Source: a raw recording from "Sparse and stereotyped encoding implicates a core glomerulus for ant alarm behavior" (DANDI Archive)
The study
The authors image odour-evoked calcium signals across the antennal lobe, the brain's first smell centre, in living clonal raider ants (Ooceraea biroi). They ask how alarm pheromones are represented across glomeruli, and how alike this is between individuals. The collection covers alarm pheromones, general odorants and a paraffin oil control.

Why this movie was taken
It is one recording of many, not chosen for what it shows, and may be uneventful. A worker (91-98 days adult; ObirOrco-QF2, 15xQUAS-GCaMP6s, ie1-DsRed) receives the alarm pheromone 4-methyl-3-heptanol (12%) from 2.3 to 7.3 s. GCaMP6s in olfactory sensory neuron axons brightens as calcium rises. Right antennal lobe, two-photon; up is lateral, right anterior, though the picture may be rotated or mirrored. Left panel: fluorescence, dim planes brightened. Right panel: largest rise among planes over the first two volumes, 0% or less (black) to +150% (white); falls are not shown, and movement or depth drift can cause speckle, patches or bright edges. Maximum projection of 8 of 33 planes (35-140 µm deep, 15 µm apart), so depth is lost and gaps are unseen. Sideways movement was corrected per plane. 40 frames, about 1.2 s apart, 0 to 47.18 s; 0.385 µm per pixel.

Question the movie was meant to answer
Does fluorescence in the antennal lobe change around the odour stimulus, and if so where, when and for how long?

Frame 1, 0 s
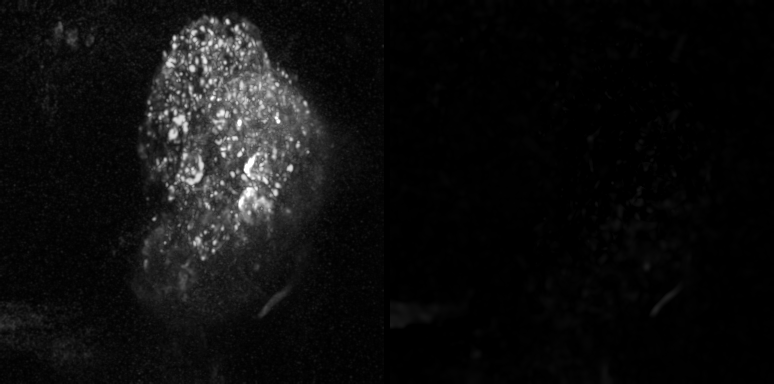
Olfactory sensory neurons in this ant's antenna send their axons into the antennal lobe, where they end in glomeruli, compact knots of synapses with projection neurons and local interneurons. In insects generally, axons whose neurons share a receptor converge on the same glomerulus, so an odour becomes a spatial pattern of activity. Clonal raider ants have roughly 500 glomeruli. Here Orco-expressing neurons carry GCaMP6s, so the signal reports calcium entering the axons and their terminals as spikes arrive, not the output of the projection neurons. The experiment asks which glomeruli 4-methyl-3-heptanol, an alarm pheromone, recruits and how long their input stays active.

The lobe is now at rest, about 2 s before odour. Axons already outline it with uneven baseline fluorescence: dense bright puncta, probably axon swellings or clustered terminals, lie over a fainter mesh of neuropil, and a few bright crescents and rings probably mark the axon-rich rims of individual glomeruli. This brightness mixes GCaMP6s abundance with resting calcium, so bright sites need not be firing. The change map is almost empty across the lobe, as expected because this volume helps define the baseline; the faint streak at its edge is more likely movement than neural activity.

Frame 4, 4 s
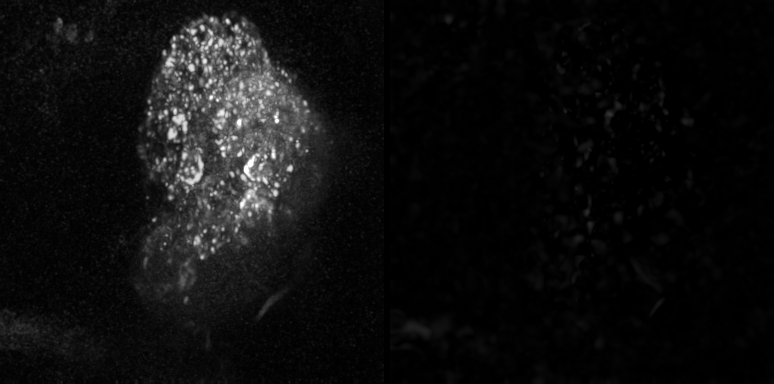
The sensory axons show no clear odour response yet, although about 1.3 s has passed since the valve-timed start of 4-methyl-3-heptanol. A faint haze of increase with one small spot appears in the medial neuropil around odour onset but is gone by the next volume, and what remains is weak scatter with no compact, glomerulus-shaped rise.

The lobe is probably moving slightly in depth instead. The axon-rich rim of one central glomerulus is bright at 0 and 2 s but dimmer at 1 and 4 s, while a fainter glomerulus near the lobe's far end does the reverse. The medial haze comes in a volume when the rim is bright, so it may belong to the same swing. Because this swing starts before odour, tissue motion, perhaps from haemolymph pumping or muscle, explains it better than calcium.

Odour may still be travelling to the antenna, and GCaMP6s itself adds some lag. Responding glomeruli could also be few, or lie between the displayed planes, so silence here does not yet mean that the pheromone goes undetected.

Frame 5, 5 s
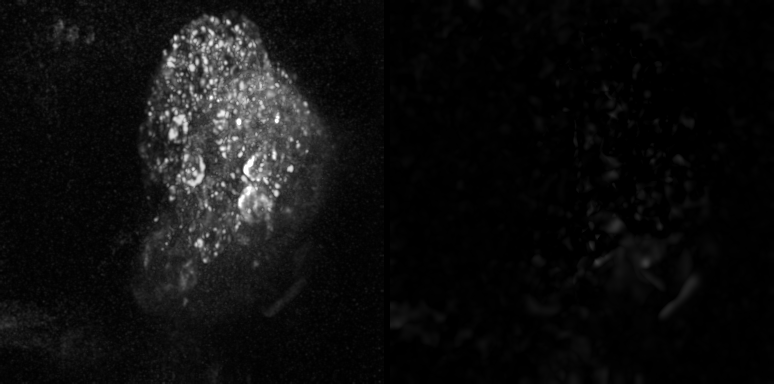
The sensory axons still show no convincing response about 2.5 s after the valve-timed onset, so 4-methyl-3-heptanol has not yet driven a strong calcium rise in the displayed planes. The change map does gain a faint haze and a small spot in the medial neuropil. These weak rises come with thin streaks, and a strand at the lobe's margin shifts sideways, so residual movement is the likeliest cause, although a weak, early response cannot be excluded.

The glomerulus whose axon-rich rim dimmed at 4 s is bright again, while the fainter one near the far end dims. This return to the 0 and 2 s appearance makes the depth swing look rhythmic, alternating from one volume to the next. The brain is probably being rocked by haemolymph pumping or muscle, and sampling every 1.2 s could disguise a faster rhythm. A real response should outlast this alternation and fill a whole glomerulus.

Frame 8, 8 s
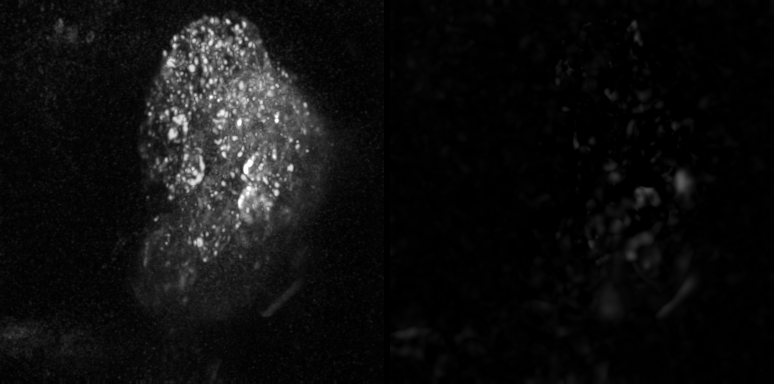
Two small parts of the antennal lobe may now be receiving pheromone-driven input. A compact rise, about 8 by 5 µm, appears near the anterior margin by 7 s and is stronger at 8 s, just after the valve-timed odour end. It lasts two volumes and lies in dim neuropil away from the brightest rims, as expected if calcium were entering the terminals of one receptor type. A fainter, broader rise begins with it in the dim medial neuropil, posterior to the marginal strand, and about doubles by 8 s. Both begin almost 5 s after the nominal onset, so slow odour delivery or a shift in depth remains possible.

The central, axon-rich glomerulus is harder to interpret. A broken ring of increase at 6 s is replaced by a smaller hollow outline at 7 and 8 s, which fits a bright rim shifting in the tissue better than a glomerulus filling with calcium. A medial crescent at 8 s lies where weak haze came at 2, 5 and 6 s and vanished at 4 and 7 s, in step with that rim, so it too looks like movement. This rim stays bright at 5 and 6 s, then dims at 7 s, so the strict volume-by-volume alternation I proposed was too simple. Most of the lobe shows no coherent rise.

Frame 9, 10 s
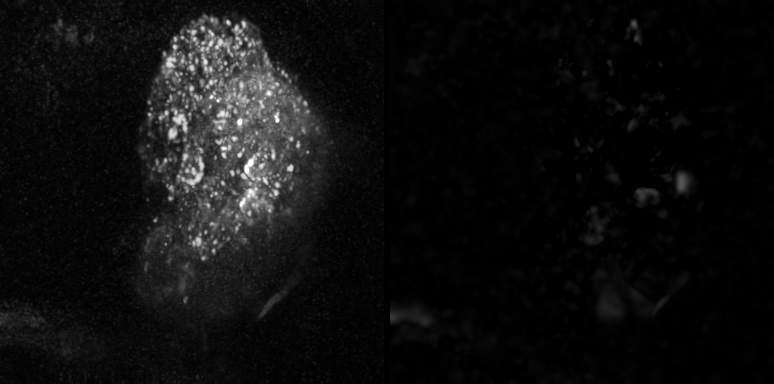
The axon terminals near the anterior margin probably remain loaded with calcium about 2.4 s after the valve-timed odour end. Their compact rise stays in place at nearly the same strength for a third volume, while patterns elsewhere rearrange, which strengthens the case for input to one glomerulus. Residual pheromone, lingering firing or slow calcium clearance and GCaMP6s decay could sustain it, but a lasting depth shift would also look steady.

The dim medial neuropil keeps its broad rise too, in the same place and at the strength it reached at 8 s. A strand beside it has visibly shifted, yet the rise has not moved with it, so this could be a second, fainter site of sensory input rather than a trace of movement.

The small hollow outline in the central glomerulus persists, so brief flicker alone no longer explains it. Yet the glomerulus's bright rim dims as the outline remains, which still favours axon-rich tissue settling at a different depth. The isolated medial crescent is gone, making sustained input there unlikely. A new patchy rise in the posterior-medial neuropil has appeared only once. Most of the lobe still shows no coherent response.

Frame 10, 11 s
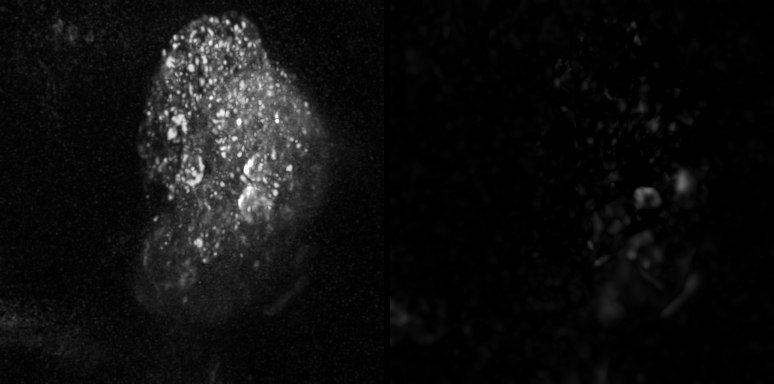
The anterior terminals reach their strongest level so far about 3.6 s after the valve-timed odour end, so their input has not yet begun to fade. The rise in the dim medial neuropil holds as well, in the place where it began. Two separate sites that start together and then stay up fit odour-driven input better than tissue sliding past one edge.

The central glomerulus is a less certain third site. Its hollow outline of increase is stronger and more nearly closed, in the same place it has held since 7 s, even though its own bright rim has dimmed and now brightened again. I gave the hollow shape too much weight as a sign of movement: in honeybees, sensory axons branch mainly in the outer regions of a glomerulus [PMC4148592], so real input could form a ring. Still, the whole glomerulus is no brighter than it was at rest, and this strengthening comes with the rim's return, so tissue moving in depth could account for it.

The posterior-medial patch seen at 10 s has broken up, and new weak medial patches appear as the marginal strand shifts and blurs, which suggests movement rather than wider recruitment.

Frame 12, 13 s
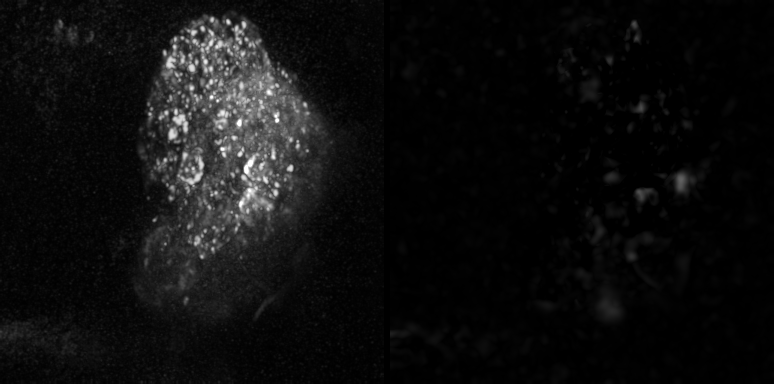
The anterior axon terminals still show no clear recovery about 6 s after the valve-timed odour end: their compact rise holds its place and nearly its strength for a sixth volume. After a brief calcium signal, GCaMP6s usually fades noticeably within a few seconds, so slow sensor decay alone is now a weak explanation. Lingering pheromone or continued firing probably sustains this input, though a lasting depth shift would also produce a plateau. The dim medial neuropil keeps pace. Its rise stays put at 12 and 13 s although the nearby strand shifts and the streak beside it disappears, so it is behaving like a second site of input.

A small group of terminals in the lateral neuropil now brightens. Their spot doubles in strength by 12 s and is still up at 13 s, nearly 5 s after odour end, too late to be tied to the pheromone with confidence.

The central glomerulus supports sensory input less well. Its nearly closed ring weakens and opens at 12 s, then remains a broken arc at 13 s, as its own bright rim stays dim. Decaying calcium could do this, but so could axon-rich tissue returning toward its earlier depth. A weak medial arc has yet to outlast the movement.

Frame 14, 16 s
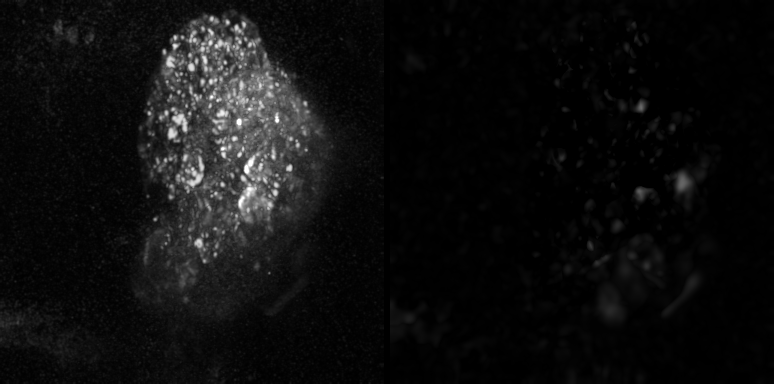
The anterior axon terminals remain above baseline about 8.4 s after the valve-timed odour end, now for an eighth consecutive volume. Their compact rise keeps its place but turns from narrow to rounder and broader by 16 s, with no sign of decay. Residual pheromone or continued firing could hold calcium up. The changing outline suggests that some movement contributes.

The dim medial neuropil has also stayed up since 7 to 8 s, through several swings of the strand beside it. This shared course makes a lasting depth shift a weaker explanation, since it would have to act on two distant sites at once. The lateral spot holds through both volumes too, so its rise at 12 s was not a flicker.

The central glomerulus keeps its broken arc, weaker at 15 s and slightly stronger at 16 s as its own axon-rich rim brightens again. This repeated coupling still favours tissue moving through the plane, though it does not exclude modest input. A weak medial arc strengthens at 15 s but spreads into a faint, patchy ring at 16 s as the marginal strand shifts and its streak of increase returns, so it gives little support for wider recruitment.

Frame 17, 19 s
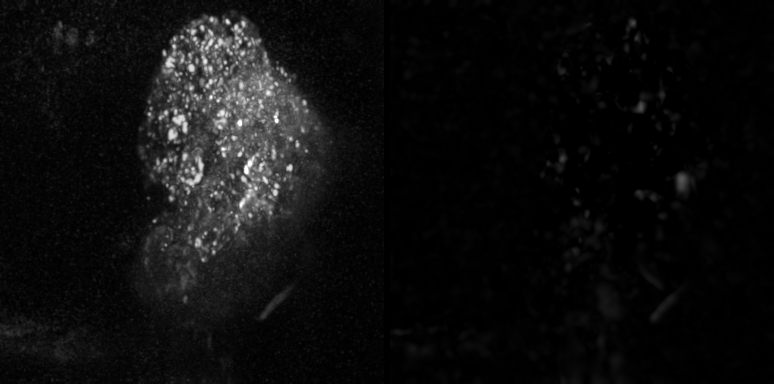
The anterior axon terminals still show their compact rise about 12 s after the valve-timed odour end, now for an eleventh volume. The broadening seen at 16 s reverses: the site is as strong as ever at 17 and 18 s, then loses about a fifth to a quarter of its rise by 19 s. The dim medial neuropil weakens in the same volume. A drop shared by both sites could be the first falling calcium, but one dimmer volume during movement is not yet recovery. The lateral spot stays up.

The central glomerulus partly follows its own axon-rich rim. Its arc is strong at 17 s, though the rim is no brighter than at 16 s, then shrinks to a thin remnant by 19 s as the rim dims and the faint glomerulus near the far end becomes clearer, with new patchy rises around it. This opposite swing, also present before odour, points to tissue tilting or moving in depth.

The medial ring has almost vanished by 19 s while the marginal strand sharpens, so it no longer suggests recruitment. Faint patches appear in the posterior neuropil beside an axon-rich glomerulus from about 17 s, too weak to read.

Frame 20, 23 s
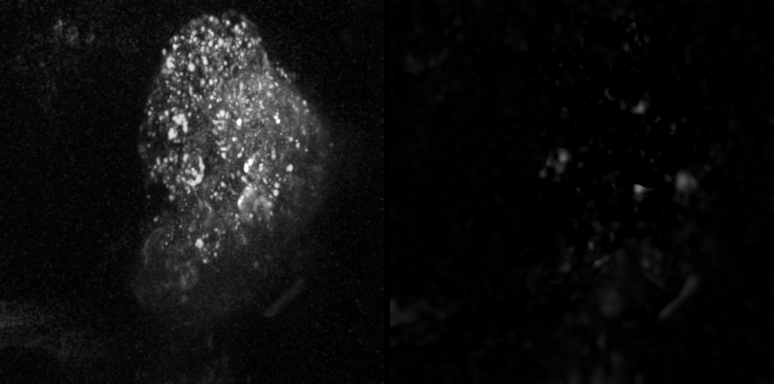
The anterior axon terminals are still above baseline in a fourteenth volume, almost 16 s after the valve-timed odour end, but their calcium is probably beginning to fall. The loss at 19 s is not regained: at 21 to 23 s the rise stays about a fifth to a quarter below its earlier plateau. Its outline broadens at 21 and 23 s and tightens at 22 s in step with the marginal strand, so movement shapes its edges while its core level steps down. The dim medial neuropil also stays slightly below its plateau.

Posterior terminals, beside an axon-rich glomerulus, form a patchy cluster that was faint from about 17 s, strengthens abruptly at 22 s and holds at 23 s, through opposite phases of that swing. The rhythm alone therefore does not explain it, but such a late, separate rise makes direct pheromone drive unlikely; spontaneous firing or slow depth drift is more plausible.

The central remnant is stronger at 21 and 23 s, weak at 22 s, which again favours movement. The small lateral spot, present since about 12 s, persists throughout, but without glomerular shape it remains ambiguous.

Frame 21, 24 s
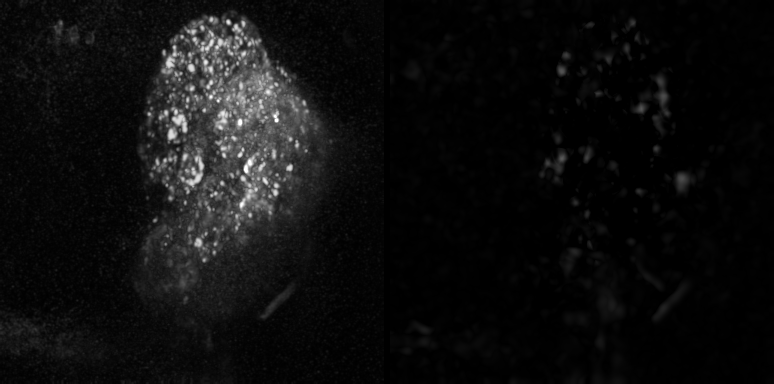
The whole lobe probably shifts in depth again rather than recruiting new sensory axons. Small rises scatter across the lateral and central neuropil, and a beaded chain appears along the anterolateral margin. In the same volume the central glomerulus's axon-rich rim dims, its remnant of increase fades, and the marginal strand sharpens and shifts. One odour-tuned receptor class should fill a compact glomerulus, whereas axon swellings sliding through the imaged planes would give such specks and edge-hugging chains. The small lateral spot now sits beside this chain, but it was up for many volumes before the chain appeared, so the two need not share a cause.

The anterior terminals keep their rise into a fifteenth volume, about 17 s after the valve-timed odour end, but weaken further, to roughly two thirds of their plateau. Part of this step may be the swing, as the outline narrows too. The dim medial neuropil remains faintly raised. Slowly ending input fits better than a fixed depth offset.

The posterior cluster lasts a third volume but weakens and becomes patchier, giving little support for a discrete burst of firing.

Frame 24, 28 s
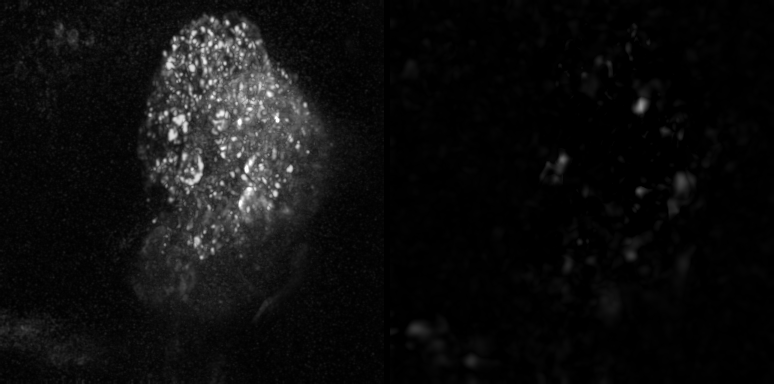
Three small axon sites now stay elevated while most of the lobe remains quiet, but only the anterior one began around the odour. Its terminals keep their rise into an eighteenth volume, about 20 s after the valve-timed odour end. The core still wavers with the swing, weaker at 25 and 27 s and partly back at 28 s, but its best is now only about two thirds of the early plateau. The dim medial neuropil has faded by a similar share and is barely visible. Two sites declining together suggest that the pheromone-driven input is slowly ending.

The lateral spot, which appeared at about 12 s, strengthens from 25 s through 28 s across both phases of the strand's swing, and the chain beside it disperses by 25 s. Growth while the anterior site fades more plausibly reflects spontaneous firing or slow drift than direct pheromone drive. The posterior cluster also persists, now for a sixth volume since it strengthened, so a sustained local change is possible there too.

The central remnant returns at 28 s with its axon-rich rim, again favouring movement. New patches in tissue beyond the lobe's posterior-medial edge suggest that the surroundings are shifting too.

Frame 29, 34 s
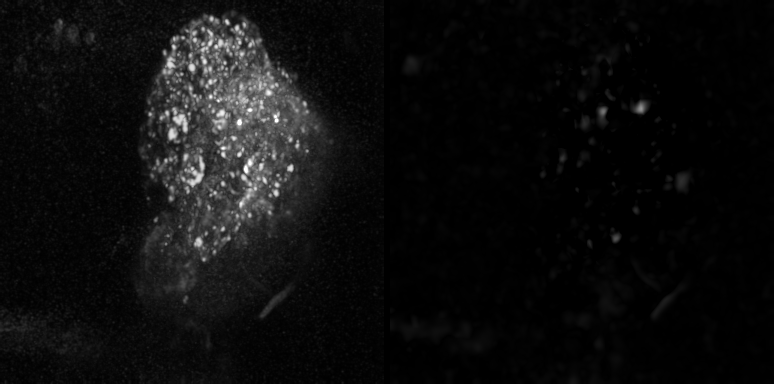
A small group of sensory axon terminals in the lateral neuropil, just posterior to the long-lasting lateral spot, brightens abruptly at 30 s, almost 23 s after the valve-timed odour end. It then stays in place, narrowing from a two-lobed patch and weakening by 34 s. Fast rise and slower fading suit a burst of spontaneous firing, but the marginal strand sharpens in the same volume, so a step in depth could also have brought these axons into view. Its lateness argues against direct pheromone drive.

The anterior terminals fall below half their plateau by 31 s and stay faint but detectable through 34 s, their twenty-third volume. The strand stays sharp over these volumes, so a change of depth may contribute, but this continues a decline that began near 19 s and ran through both phases of the swing. Slowly clearing calcium explains that better.

Slow drift is nevertheless real. The central glomerulus's axon-rich rim has lost nearly a third of its resting brightness, while the lateral tip of the lobe has lost only a few percent, too uneven for simple bleaching. The posterior cluster shrinks to remnants by 34 s, so its elevation was not permanent. The lateral spot persists through the step.

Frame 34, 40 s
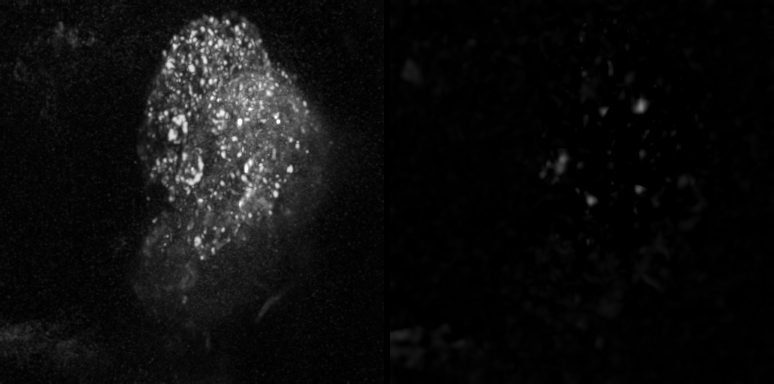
Sensory axon terminals in the posterior-medial neuropil, medial to an axon-rich glomerulus, probably undergo a brief calcium transient. A faint rise at 36 s becomes compact and strong at 38 s, peaks with a second lobe at 39 s, then weakens by 40 s. The marginal strand nearly vanishes at 38 s and returns at 39 s, so this rise spans opposite phases of the swing and movement alone explains it less well. Coming about 30 s after the valve-timed odour end, it is more plausibly spontaneous firing than pheromone drive.

The anterior terminals continue to fade and are only a faint, diffuse trace by 40 s. Their decline now also continues through the renewed swing, which favours slowly ending input, although slow depth drift remains possible.

The posterior cluster strengthens again by 40 s, so its shrinkage at 34 s was a lull. The lateral spot holds steady, while its posterior neighbour shrinks to a small remnant, consistent with a burst fading.

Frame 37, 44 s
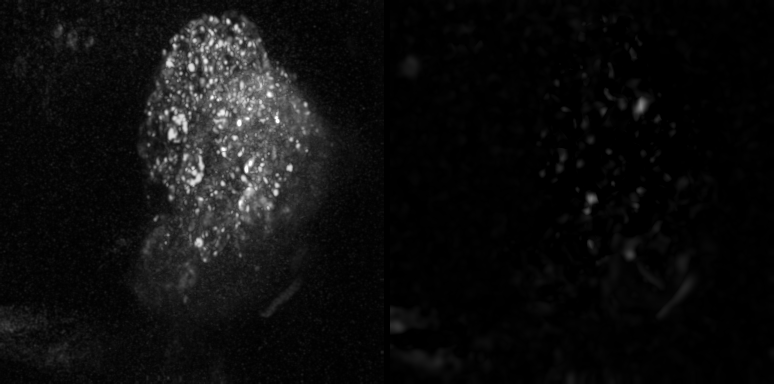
The posterior-medial axon terminals are active again, or still, so calling their rise a brief transient was premature. From their low at 40 s they strengthen at 41 s, regain the second lobe and hold through 44 s. The marginal strand swings through both phases meanwhile, so the rhythm alone does not explain this. Repeated spontaneous firing is plausible about 36 s after the valve-timed odour end, though slow depth drift could also sustain it.

The lobe probably shifts further by 44 s: specks scatter across it as the strand blurs and gains a streak of increase. A medial spot returns in the same volume, where a crescent flickered at 8 s, and the central glomerulus's rim brightens with it, so it is movement rather than recruitment.

The posterior cluster breaks up at 41 s, partly regroups, then weakens by 44 s, while the lateral spot stays up. The anterior terminals stop fading and keep a faint trace, so their input has mostly ended or the residue is a small depth offset.

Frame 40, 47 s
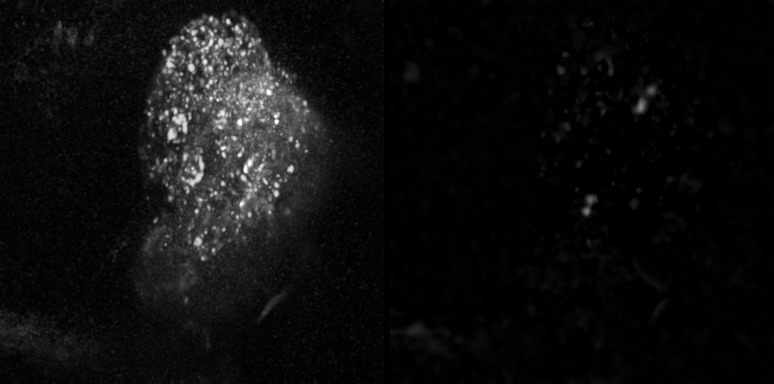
The lobe ends the recording with two small groups of sensory axon terminals elevated, neither of them convincingly driven by 4-methyl-3-heptanol. The posterior-medial terminals weaken at 45 s, then regain a clear second lobe by 47 s. The lateral spot, up for many volumes, gains a neighbour on its anterolateral side at 46 s that holds at 47 s. Almost 40 s after the valve-timed odour end, spontaneous firing or slow depth drift is likelier than pheromone input.

The scatter and the medial spot at 44 s subside by 45 s as the marginal strand sharpens, supporting a brief shift of the tissue. The posterior cluster has largely dispersed.

The anterior terminals remain the best candidate for an odour response: they rose near 7 s, held a plateau from 11 to 18 s, then faded gradually to the faint, patchy trace left now. The dim medial neuropil rose and faded over the same course and is also almost back to rest. A matched rise and slow decay at two distant sites is hard to explain by movement alone. The response is therefore probably real but sparse, with no widespread recruitment in the displayed planes.

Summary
Olfactory sensory neurons carry spikes from the antenna into antennal-lobe glomeruli, and GCaMP6s reports calcium in their axons. In insects generally, each glomerulus pools neurons sharing a receptor, so an odour should raise calcium in compact, glomerulus-sized sites. Here 4-methyl-3-heptanol was given from 2.3 to 7.3 s, yet most axons showed no coherent rise. One compact site near the anterior margin brightened at about 7 s, held a plateau from 11 to 18 s, stepped down at 19 s, fell below half by about 30 s and left only a faint trace by 47 s. A dimmer, broader patch in the medial neuropil followed almost the same course. The central glomerulus gained a ring of increase from 7 s, fullest at 11 s, but it varied partly with the glomerulus's own axon-rich rim, and the glomerulus as a whole was no brighter than at rest, which pointed to tissue moving in depth. Other small sites rose later: a lateral spot from 12 s that strengthened to 28 s and lasted, a posterior cluster faint from 17 s and clear at 22 s, a lateral neighbour at 30 s and posterior-medial terminals from 36 s. These are probably spontaneous firing or drift.

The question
Largely answered for the displayed planes. Fluorescence does change around the stimulus, at two sites: the anterior terminals and the dim medial patch. Both are absent before odour, appear at 7 to 8 s and fade together over the next 30 s, far beyond the 5 s stimulus. Two other recordings from this ant with the same pheromone, at 12% and 3%, show rises at closely matching places, with the same 7 to 8 s onset and slow decline. That repeatability makes a chance shift in depth unlikely, and suggests that the delay of almost 5 s belongs to odour delivery or to this input. I hold an odour-linked response with moderate confidence: no paraffin oil control was examined, so an effect of the air stream cannot be excluded. No widespread response appears, and 15 µm gaps between planes cannot show that other glomeruli were silent.

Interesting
1. The anterior and medial terminals stayed elevated long after odour end and then declined slowly. Lingering pheromone or continued firing could keep alarm input active. Confidence is moderate that the course is real, low on its cause. Paraffin oil controls, a measured odour time course at the antenna and all planes analysed would test it.

2. Local rises began about 5 to 30 s after odour end, at different sites and times, some persisting through the movement rhythm. The lateral spot did not recur at its matching place in this ant's two other recordings, which argues against pheromone drive. They could be spontaneous firing in separate receptor classes, or slow drift. Confidence is low. Spontaneous calcium events are known in these neurons in clonal raider ant pupae [PMC13733831], but that does not show them in adults. Long recordings without odour, with a co-expressed calcium-insensitive marker in the same axons, would separate these, and silencing the antennal nerve should abolish true firing.

3. The central glomerulus's rim, the faint far-end glomerulus and the marginal strand often changed together, starting before odour. Haemolymph pumping or muscle probably rocks the brain. The same rim also lost about a third of its brightness by the end while the lateral tip barely dimmed, so slow drift probably adds to the rhythm. I am fairly confident of movement, less of its source. Fast single-plane imaging alongside heart and muscle recording would test this.

